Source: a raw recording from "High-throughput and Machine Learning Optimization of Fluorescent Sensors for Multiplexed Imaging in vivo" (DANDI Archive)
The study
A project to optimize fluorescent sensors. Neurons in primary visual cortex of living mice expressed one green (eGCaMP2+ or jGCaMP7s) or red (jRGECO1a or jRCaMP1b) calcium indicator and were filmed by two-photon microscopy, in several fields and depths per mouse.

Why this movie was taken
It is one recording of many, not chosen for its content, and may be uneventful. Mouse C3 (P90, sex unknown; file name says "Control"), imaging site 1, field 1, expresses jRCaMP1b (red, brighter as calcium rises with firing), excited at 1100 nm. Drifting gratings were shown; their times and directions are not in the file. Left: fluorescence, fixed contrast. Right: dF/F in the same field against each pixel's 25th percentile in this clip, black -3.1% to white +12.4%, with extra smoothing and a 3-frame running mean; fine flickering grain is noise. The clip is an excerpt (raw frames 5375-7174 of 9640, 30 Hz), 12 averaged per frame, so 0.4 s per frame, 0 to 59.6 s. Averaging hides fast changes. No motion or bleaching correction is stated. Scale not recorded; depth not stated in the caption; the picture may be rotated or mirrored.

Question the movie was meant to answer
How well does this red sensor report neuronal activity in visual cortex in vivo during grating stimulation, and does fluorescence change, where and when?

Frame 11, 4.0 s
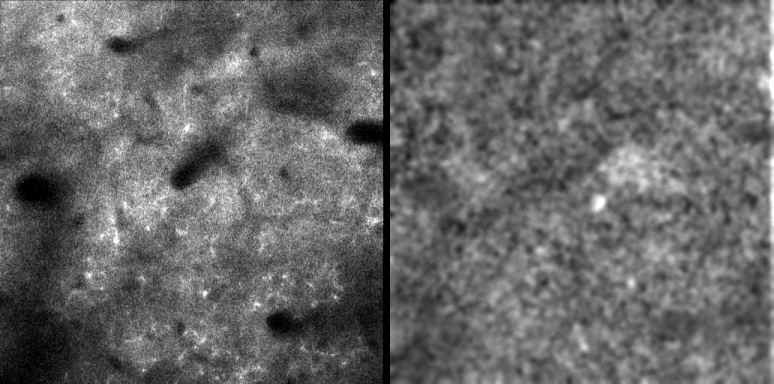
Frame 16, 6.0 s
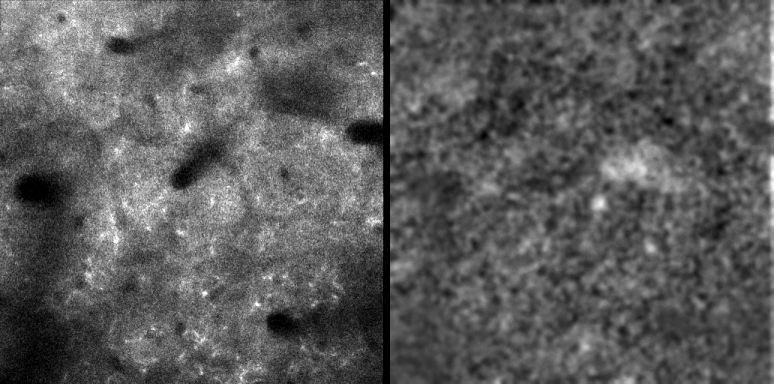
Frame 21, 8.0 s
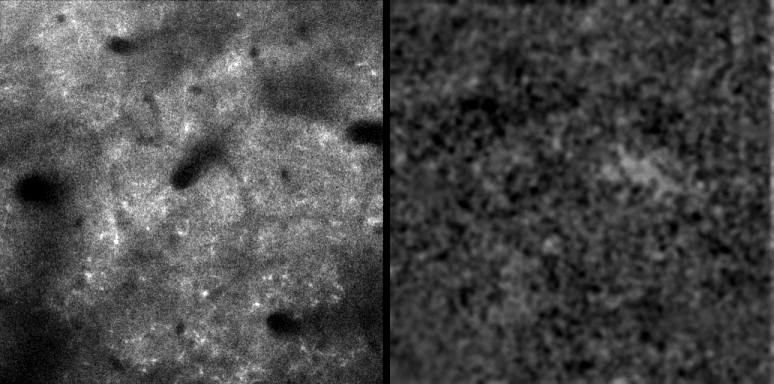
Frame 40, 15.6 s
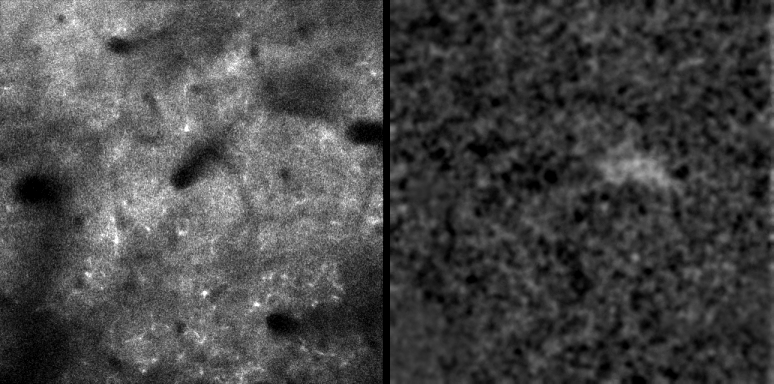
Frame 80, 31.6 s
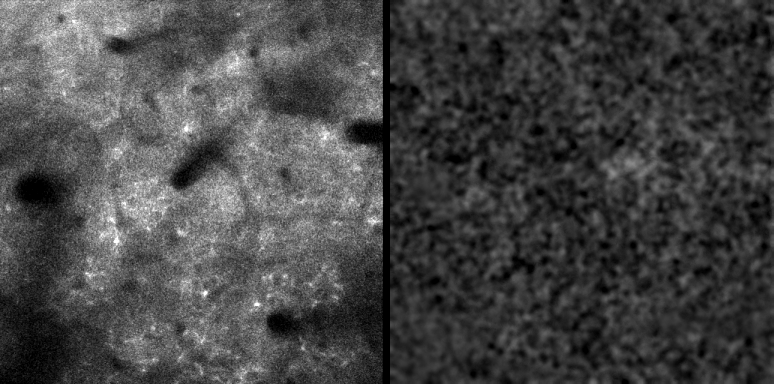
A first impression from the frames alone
Local calcium events return after four waves (32 s) and skip the waves between. Seen: the pair flanking the vessel is bright at about 3-6 s and again at 34-36 s. The pair toward the broad shadow is bright at about 18-22 s and again at 50-54 s. Neither pair shows a strong event in the other pair's waves. Known: many V1 neurons respond to both opposite directions of one orientation. Inference: if gratings step in ordered 45° increments every 8 s, four waves later is the opposite direction, so these are orientation-tuned somata or processes reported by jRCaMP1b. Each pair was seen only twice, and stimulus times are absent.

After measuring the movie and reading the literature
Four spots recur after four grating waves
In the visual cortex of a mouse shown moving stripes, four of four chosen cell-sized spots each lit up most strongly at two stimulus waves 32 seconds apart, as would be expected if each responds to one stripe angle, although the stimulus times needed to prove this are missing.

What is missing comes first. There is no stimulus log, so orientation tuning cannot be computed, and a 60 s clip cannot show the 64 s repeat. The one available test for ordered steps, whether neighbouring waves resemble each other more than orthogonal ones, gave no support. The recurrence is seen; its cause is inferred.

Seen: 4 of 4 named spots have their two strongest waves four apart. In raw fluorescence divided by the surrounding ring, the pair flanking the oblique vessel rises 7.5-12.6% in waves 1 and 5, and the pair toward the broad shadow 11.6-20.5% in waves 3 and 7. Each is at most 3.7% in the other pair's waves, against a random-disc SD of 1.3%. They were picked by eye and form two co-active pairs, so they count as about two cases. B1 also responds weakly at waves 4 and 8.

Among automatic spots in this field 7 of 21 show the same spacing, against 3.0 expected; without the named spots the pattern remains at p = 0.029. A second field of this mouse shows it in 17 of 33 well-separated spots, against 4.7. The third field of this mouse and three jRGECO1a fields of another do not show it reliably. The claim therefore covers two of three jRCaMP1b fields in one mouse.

The best explanation is ordinary orientation tuning. Many V1 neurons respond to one edge orientation drifting either way (established knowledge). The paper that introduced these sensors used 4 s of blank, 4 s of grating, eight directions 45° apart and 40 trials in 320 s; this file has 8 s waves and lasts 321 s. If directions step in order, four trials later is the opposite direction. A four-stimulus cycle would look alike here. Many strong spots lack a response four waves later (9 of 22 in 582, 52 of 64 in 591), which speaks against simple repetition of one stimulus but could also be unreliable firing.

Could processing make this? Averaging 12 frames, smoothing and a per-clip baseline blur events over about a second and cannot create a 32 s interval in separate spots; the raw panel, without the dF/F baseline, shows it, and in-plane shift is at most 0.05 px. The excerpt matters differently: one minute gives only two events per spot. Averaging also hides onset times. Axial motion is unmeasured.

The nearest opened paper, PMC4846379, already reports trial-stable, orientation-tuned jRCaMP1b responses in mouse V1. Nothing biological is left as new. The full 40 trials with the stimulus log would settle the cause.

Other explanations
1. A four-stimulus cycle of 32 s, the same stimulus recurring: about 20%. Predicts the same recurrence within one minute. Against: the published eight-direction protocol of matching timing, and the many strong spots with no response four waves later, though unreliable firing could also cause that.

2. Chance pairing plus selection by eye: about 10% for the four named spots. For: only two events each, effectively two pairs, and 4 of 5 other movies not above chance. Against: remainder of this field p = 0.029, and 582 repeats it at p = 0.009 after thinning.

3. A shuffled direction order that happens to place like orientations four trials apart here: about 5%. The 582 repeat at a different point of its session argues against it; lack of an ordered-step signature leaves it open.

4. Motion, focus or processing artefact: under 2%. In-plane shift at most 0.05 px. Axial movement is not measured, but A and B light in different waves within one field.

5. Neuropil or blood-flow wave: under 2% for the spots, which survive division by the local annulus.

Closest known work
Nearest: PMC4846379 (opened by passages), Dana et al. 2016, the jRCaMP1b/jRGECO1a paper. Same sensor, V1, 1100 nm and a protocol of matching timing; reports transients stable across trials and tuned to orientation, with jRCaMP1b OSI distributions (by caption, Fig. 3 and its supplement 1). Differs: uses known directions; here only recurrence in an unlabelled minute. Nothing biological is left as new.

PMC6181368 (opened by passages): jRGECO1a transgenic mice, 8 directions, 5-trial averages, OSI. Different sensor.

PMC10441480 (opened by passages): indicator engineering by machine learning; no matching in vivo result found.

PMC4338011 (not opened; abstract): isoflurane leaves orientation selectivity and lowers direction selectivity in mouse V1. Anaesthesia state here is unknown.

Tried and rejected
Measurements against the reading:
- Best-two-waves-four-apart is not above chance in 580, 591 or 593 at any of ten wave phases. 587 reaches p = 0.035 at one of ten phases only and p = 0.14 after thinning.
- Lag-32 contrast beats the maximum of random locations in 576 (0.237 against 0.184) and 582 (0.218 against 0.122), not in 580 (0.085/0.100), 591 (0.080/0.114), 593 (0.023/0.069) or 587 (0.054/0.106). Random sets include real cells, so this null is conservative. Bootstrap intervals in 591 and 587 exclude zero, but their random-location means (0.049, 0.051) do not allow that to count.
- The result depends on wave phase: in 582 it is p < 0.03 unthinned from 6.4 through 1.6 s and at 2.4 s, but p = 0.10-0.14 at 3.2-5.6 s, where windows straddle the blank; the count falls from 26 to 18 of 56 at 1.6 s. Thinned 576 is p = 0.084 at phase 0.0 and not significant at 4.8-6.4 s.
- Ordered 45° steps: no support.
- A fifth spot (166,151) peaks between waves at 46-47 s, with no lag-4 pattern.
- The diffuse patch has another time course.

Withdrawn: the binomial p of about 1e-8 for 582, which treats spots as independent; the wave permutation (about 0.01, near its floor) replaces it.

Rejected as causes: in-plane drift and dF/F display scaling (raw panel agrees).

